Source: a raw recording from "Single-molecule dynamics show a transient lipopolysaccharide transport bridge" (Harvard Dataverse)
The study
The authors label one subunit (LptA, B, C, D or E) of the machine that carries LPS from the inner to the outer membrane and film it in bacteria (inferred to be live Escherichia coli) by TIRF microscopy, which lights only the side of each cell next to the coverslip.

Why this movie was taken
It is one of several recordings of LptB with an LPS-synthesis (LpxC) inhibitor, collected alongside untreated controls to measure spot lifetimes. Grey is labelled LptB, the cytoplasmic ATPase of the inner-membrane complex; tag and dye are unknown. Treatment and subunit are inferred from file names; compound, dose and duration are unknown. There is one panel, with no cell outlines and no stimulus during filming. It has 150 frames 0.50 s apart (0 to 74.8 s), the start of a 200 s recording. A spot-rich 30.7 µm square was cropped and enlarged to 0.080 µm per pixel, smoothed and background-subtracted, with fixed contrast and no bleach or drift correction. The brightest objects saturate. Spots can also vanish by bleaching, blinking or leaving the lit zone; some may be dye on the glass. Brightness and spot counts cannot be compared between movies.

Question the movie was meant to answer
How long do labelled LptB spots stay visible and in place when LPS synthesis is inhibited, for comparison with untreated cells?

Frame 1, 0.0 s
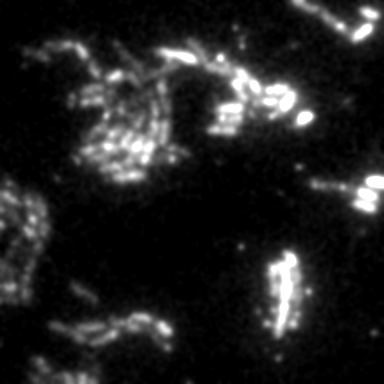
LptB works here as the cytoplasmic motor of the LPS export line. From other work, an LptB dimer hydrolyses ATP beneath LptF and LptG, which lift LPS out of the inner membrane; the LPS then passes through LptC and a periplasmic LptA bridge to LptD/E, which inserts it into the outer leaflet of the outer membrane. LpxC catalyses the committed step of LPS synthesis, so inhibiting it should starve the machine of cargo. The experiment asks whether LptB then stays in place for a different time: a complex docked to a bridge should be held near one spot, whereas an unbridged one could diffuse in the inner membrane.

At the start, the presumed E. coli lie in chains and tightly packed side-by-side clusters, and labelled LptB is dense enough in most cells to trace whole short rods, with brighter patches inside them. Single complexes therefore cannot yet be separated in most cells. Labelling differs strongly between neighbours: some rods saturate, perhaps because they took up more dye or are damaged, while others are faint. The few isolated spots outside the clusters may be dye on the glass. One frame cannot show whether LptB is held or moving, nor whether LPS is depleted.

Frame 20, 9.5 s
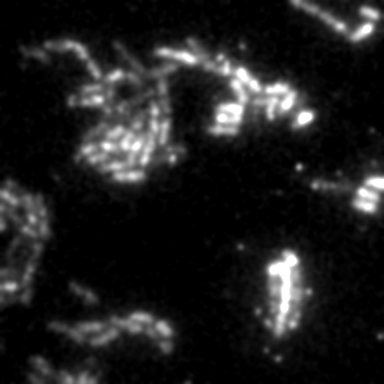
LptB shows two behaviours within the same membranes: some of it stays put for seconds while the rest shifts. In the side-by-side stack, a compact LptB spot near one end of the middle rod is already present at 0 s, broadens briefly around 2 to 4 s, and is still there at 9.5 s, within about 0.2 µm of where it began. That is compatible with a complex held by its bridge, but a local aggregate would look the same. In the neighbouring bright cluster, a compact spot stands out around 6 to 8 s and gives way to a rod-shaped signal by 9.5 s, probably because LptB spreads along the inner membrane, although cell rocking could also do this.

The cells themselves keep their places, so most patch changes inside them reflect LptB or its dye. Most clusters keep 90 to 100% of their light, so there has been little bleaching and no coordinated release of LptB. Two isolated spots outside the clusters stay fixed, strengthening the case for dye on the glass, and a spot beside the upright cluster loses about 40% of its light between two frames at 7 s, as one of a few dyes bleaching or leaving would do. Crowding still prevents reading single-complex lifetimes in most cells, and no effect of LPS depletion can be judged without the controls.

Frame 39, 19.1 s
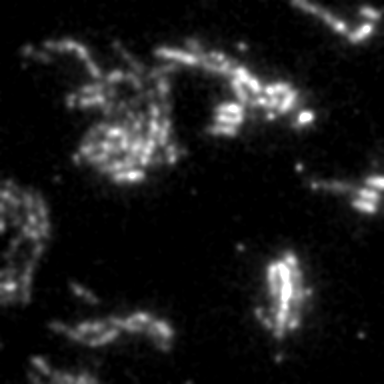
LptB thins out at its held site during this interval. In the side-by-side stack, the compact spot seen from the start holds its place at full brightness through about 14.6 s, weakens from 15.1 s, and is level with the rest of its rod by 17.6 s. It brightens again at the same place for a frame or two at about 17 and 18 s, and at 19.1 s the rod is lit almost evenly. The bright stay therefore lasted at least 14 to 15 s, its beginning unseen. The loss fits LptB leaving a held site and spreading along the inner membrane, but bleaching, blinking or movement out of the lit zone could also contribute; the brief returns favour exchange or blinking over permanent bleaching. The spot saturated, so its molecules cannot be counted.

Elsewhere LptB keeps redistributing: in the lowest rod of the large cluster, a concentration that was already there dims and then brightens by about a fifth from 16 s, staying bright at 19.1 s, while patches in adjacent rods change although the cells stay put. This suggests a mobile membrane pool with temporary concentrations, not one fixed array. Two isolated spots outside the cells still have not moved, as expected for dye on glass. Whether cargo loss shortens or lengthens these stays remains untested here.

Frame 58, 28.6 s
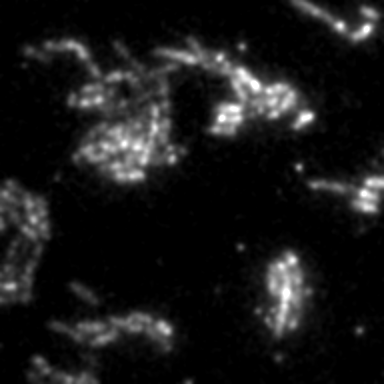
LptB refills the site it had left: the spot in the middle rod of the side-by-side stack flashes at 21.6 s and is steady from about 23 s to 28.6 s, in the same rod and within 0.1 µm of the spot that faded at about 15 s. A position that empties for several seconds and fills again suggests a preferred place fed from the mobile pool, though dye blinking or part of the cell leaving the lit zone could mimic it. In the large cluster, the concentration in the lowest rod falls back at about 22 s to its earlier, weaker level but keeps its position. Its bright phase lasted only about 5 s, on top of LptB that never left.

The small cell at the end of the chain looks more elongated as it dims from saturation; dimming that unmasks its shape explains this as well as LptB moving along its inner membrane, and tilting is a further alternative. The brightest rod in the upright cluster also dims, compatible with bleaching. Two isolated spots remain fixed, but another shifts by about 0.3 µm near 19 s and then stays, so it may be loosely attached material. Bridge docking remains plausible for the refilled site, but cargo dependence is still untested.

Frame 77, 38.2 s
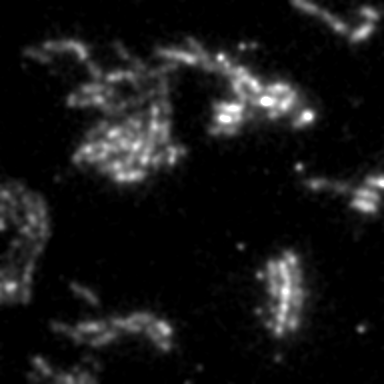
LptB redistributes reversibly, which bleaching alone cannot explain. In the middle rod of the side-by-side stack, the refilled spot stays compact to 33.1 s. Between 33.1 and 36.6 s it lengthens along the rod without dimming, its centre moving about 0.2 µm, and at 38.2 s it remains a short, bright patch. More LptB may have joined beside the original site, or part of the pool may have begun sliding along the inner membrane.

In the small cell at the chain's end, one lobe of signal drops out at 31.6 s, is back by 33.1 s and drops out again at 35.6 s, leaving a single spot; changes this abrupt fit blinking or a few molecules entering and leaving the lit zone better than slow spreading. In the adjoining cluster, a bright spot occupies one place in a rod from about 30 to 36 s and fades by 36.6 s; another, saturated spot then appears about 0.5 µm along at 37.7 s. The jump takes one frame and adds at least as much light as each of the two near-equal steps, at 7 and 34.6 s, in which a spot beside the upright cluster lost most of its light. Arrival or recovery of very few dyes could therefore produce it. A compact spot along the chain meanwhile holds its place for the whole interval and brightens in one step at 30 s, compatible with docking, an aggregate or a second molecule joining it. None of this separates cargo depletion from normal exchange.

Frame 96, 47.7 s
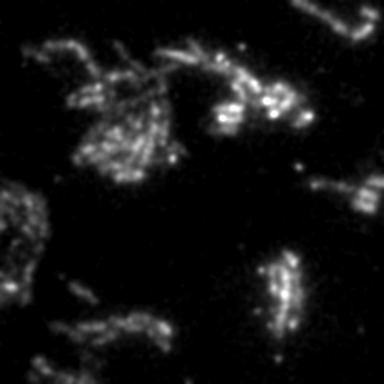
Some membrane sites keep regaining LptB while the amount there fluctuates, as if molecules exchange around a preferred position. In the middle rod of the side-by-side stack, the patch shortens by 39.7 s, varies in length, and at 47.7 s is again compact at the site it refilled at about 23 s. The pool therefore did not slide away. This phase has lasted about 25 s, although its individual molecules may not have.

In the adjoining cluster, the saturated spot loses its peak from 40.2 to 41.7 s and is bright again in the same place from about 42.2 s, while a second is distinct beside it at 41.2 s, weakens, then is bright at 47.7 s: recapture or blinking could explain both. At the large cluster's edge, a short rod-like signal narrows to one spot by about 43 s, still present at 47.7 s, through local gathering or selective loss of the surrounding dye.

Outside the cells, a fixed spot that had kept the same brightness for 38 s vanishes between two frames at 38.7 s, the behaviour of a single dye bleaching or detaching. A spot beside the upright cluster goes at about 41.5 s, and one appears about 0.3 µm away at 46.2 s. Disappearance alone therefore cannot measure LptB release or the inhibitor's effect.

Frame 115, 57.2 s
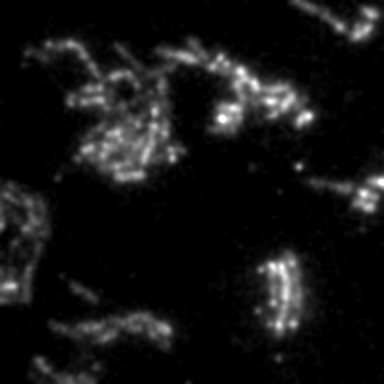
LptB keeps one site occupied while a similar concentration nearby breaks up, so the difference is local rather than a field-wide change. In the middle rod of the side-by-side stack, the spot stays compact and saturated and stands out from its rod more strongly than before, bringing this phase of occupancy to about 34 s. In the adjoining cluster, the saturated spot broadens around 50.7 s and has lost its peak by 52.2 s, about 9 s after it re-formed, leaving a band along its rod and only a weaker return near 54 s. LptB probably spread along the inner membrane, though bleaching of part of the pool could contribute. Its partner spot weakens, brightens at 55.7 s and fades again, compatible with recapture or blinking.

At the large cluster's edge, the single spot becomes a short rod or pair again, so permanent dye loss alone cannot explain its earlier narrowing. In the small cell at the chain's end, the lobe lost at 35.6 s is back at about 53 s, making two peaks. Along the chain, a further spot becomes distinct beside the long-held one by 55.7 s, probably LptB gathering locally. Such varied stays resemble a mixture of held and mobile LptB, but cannot reveal whether cargo loss shifts the balance.

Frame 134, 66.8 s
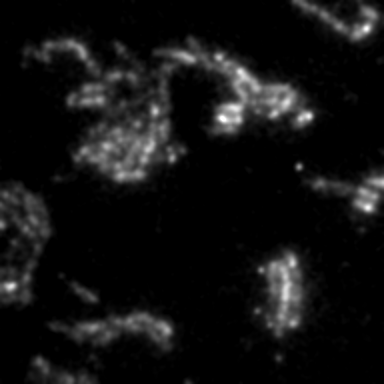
LptB stays concentrated at the stack's held site while nearby gatherings disperse, so the membrane still combines held and mobile pools. In the middle rod, the saturated spot persists apart from one dim frame at 65.8 s and broadens slightly along the rod, bringing this phase of occupancy to about 44 s. It is not unique: compact spots along the chain and at the large cluster's edge have kept their places since the start. Docking to a bridge could hold LptB at such sites, but long-lasting signals also fit aggregates or sites that keep being refilled.

Along the chain, two neighbouring LptB spots are distinct through 58.7 s and give way to a more continuous signal by 60.2 s, probably as LptB spreads along the inner membrane, while the long-held spot remains in place. In the upright cluster, the spot at the end of the brightest rod disappears between two frames at 57.7 s and one at the opposite end of the cluster by 60.2 s, as a dye bleaching or LptB leaving would do, yet two other end spots persist.

Outside the cells, a spot appears beside the fixed one at 63.8 s and is gone by 64.8 s, probably stray dye touching the glass. Such brief visits could be mistaken for short LptB stays; the inhibitor's effect remains untested.

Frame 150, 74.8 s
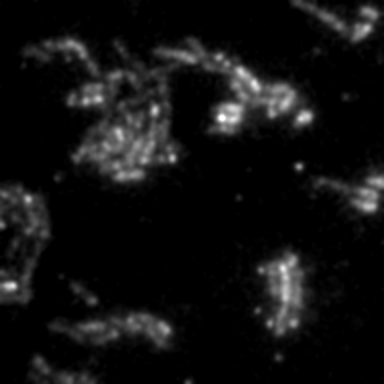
LptB empties and refills the stack's held site again, which supports a reused place over one permanently held cluster. In the middle rod, the saturated spot holds through 69.3 s, drops at 69.8 s, returns for a frame, and is low at 70.8 to 71.3 s. It is bright again from 71.8 s, now with a second spot farther along the rod; by 74.8 s the original one again dominates. The rod's far end also lit briefly at 67.3 to 67.8 s, so LptB signal shifts along the whole rod. Recapture of mobile LptB at a preferred position would explain this, but blinking or brief movement out of the lit zone could too. With the earlier gap at about 15 to 21 s, the site has been used on and off for the whole recording, not by a continuous bright signal.

Elsewhere the small cell at the chain's end keeps two lobes until about 72.5 s, when the brighter one dims and the other becomes the stronger, and a spot in the large cluster peaks at 73.3 s, then lengthens. Continuous spot lifetime therefore underestimates site use, and LpxC inhibition's effect remains unresolved without the untreated controls.

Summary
LptB is the ATPase beneath LptF and LptG. From other work, ATP hydrolysis by LptB drives LPS out of the inner membrane and along a periplasmic bridge to LptD/E. LpxC inhibition should reduce that cargo, and in E. coli it has also been seen to cause loss of LptA and LptD, the bridge and its outer-membrane end (PMC8727689). This movie measures neither.

The cells largely kept their places while LptB inside them gathered, stayed and spread again. In the side-by-side stack, one site near the end of a middle rod was bright from 0 to about 14.6 s, nearly level with its rod until about 21 s, bright from about 23 to 69.3 s, low at 70.8 to 71.3 s and bright again from 71.8 s. A spot in the chain's adjoining cluster appeared in one frame at 37.7 s, dropped out from 40.2 to 41.7 s and lasted until about 50.7 s. Spots along the chain and at the large cluster's edge kept their places throughout. Unsaturated clusters dimmed with a time constant of about two minutes, which fits bleaching. The behaviour resembles a mobile membrane pool with holding sites, but docking, aggregation and blinking were not separated.

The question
The movie answers this partly. Conspicuous LptB concentrations stayed bright and in place for about 9 s (42.2 to 50.7 s), at least 14 to 15 s (0 to 14.6 s), about 46 s (23 to 69.3 s) or the whole 75 s. These are a few examples, not a lifetime distribution. Field-wide dimming is slower than the shorter stays, so bleaching alone is unlikely to end most of those, although a single dye can bleach at any moment. Most cells are too crowded to resolve single complexes. One off-cell spot persists throughout, so persistence alone does not prove docking.

Across the dataset, a spot's position was occupied 20 s later in about a third to a half of cases in three treated recordings and about a fifth in two untreated ones. This does not support a simple release of LptB from fixed positions. It also counts refilled sites and fixed rod outlines, the cells' fluorescence pattern is steadier in the treated fields, and one control drifts, so it cannot be read as an effect on LptB lifetime.

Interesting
1. LptB returns to one site near a rod end (lost at about 15 s, steady again from about 23 s; lost at 70.8 s, back at 71.8 s). This could be a preferred docking place refilled from the mobile pool. Confidence is moderate for site reuse, low for docking. Sparse labelling with two dyes, plus LptD co-imaging, would test exchange and bridging.

2. LptB spots sit near rod ends in the upright cluster; two last throughout, while one vanishes in a single frame at 57.7 s. In other work, new LPS reached the E. coli surface along the cylinder and at the division site but not at old poles (PMC11898776), so LptB held at an old pole may be idle. Confidence is low. A membrane dye and isolated cells would map the poles and correct for the lit depth.

3. In the small cell at the chain's end, one lobe of signal switches off at 31.6 s, on by 33.1 s, off at 35.6 s and on by about 53 s. Such abrupt switching suggests blinking or a few molecules entering and leaving the lit zone, though tilting remains possible. Confidence in redistribution is low. An unrelated inner-membrane marker imaged simultaneously would distinguish these.

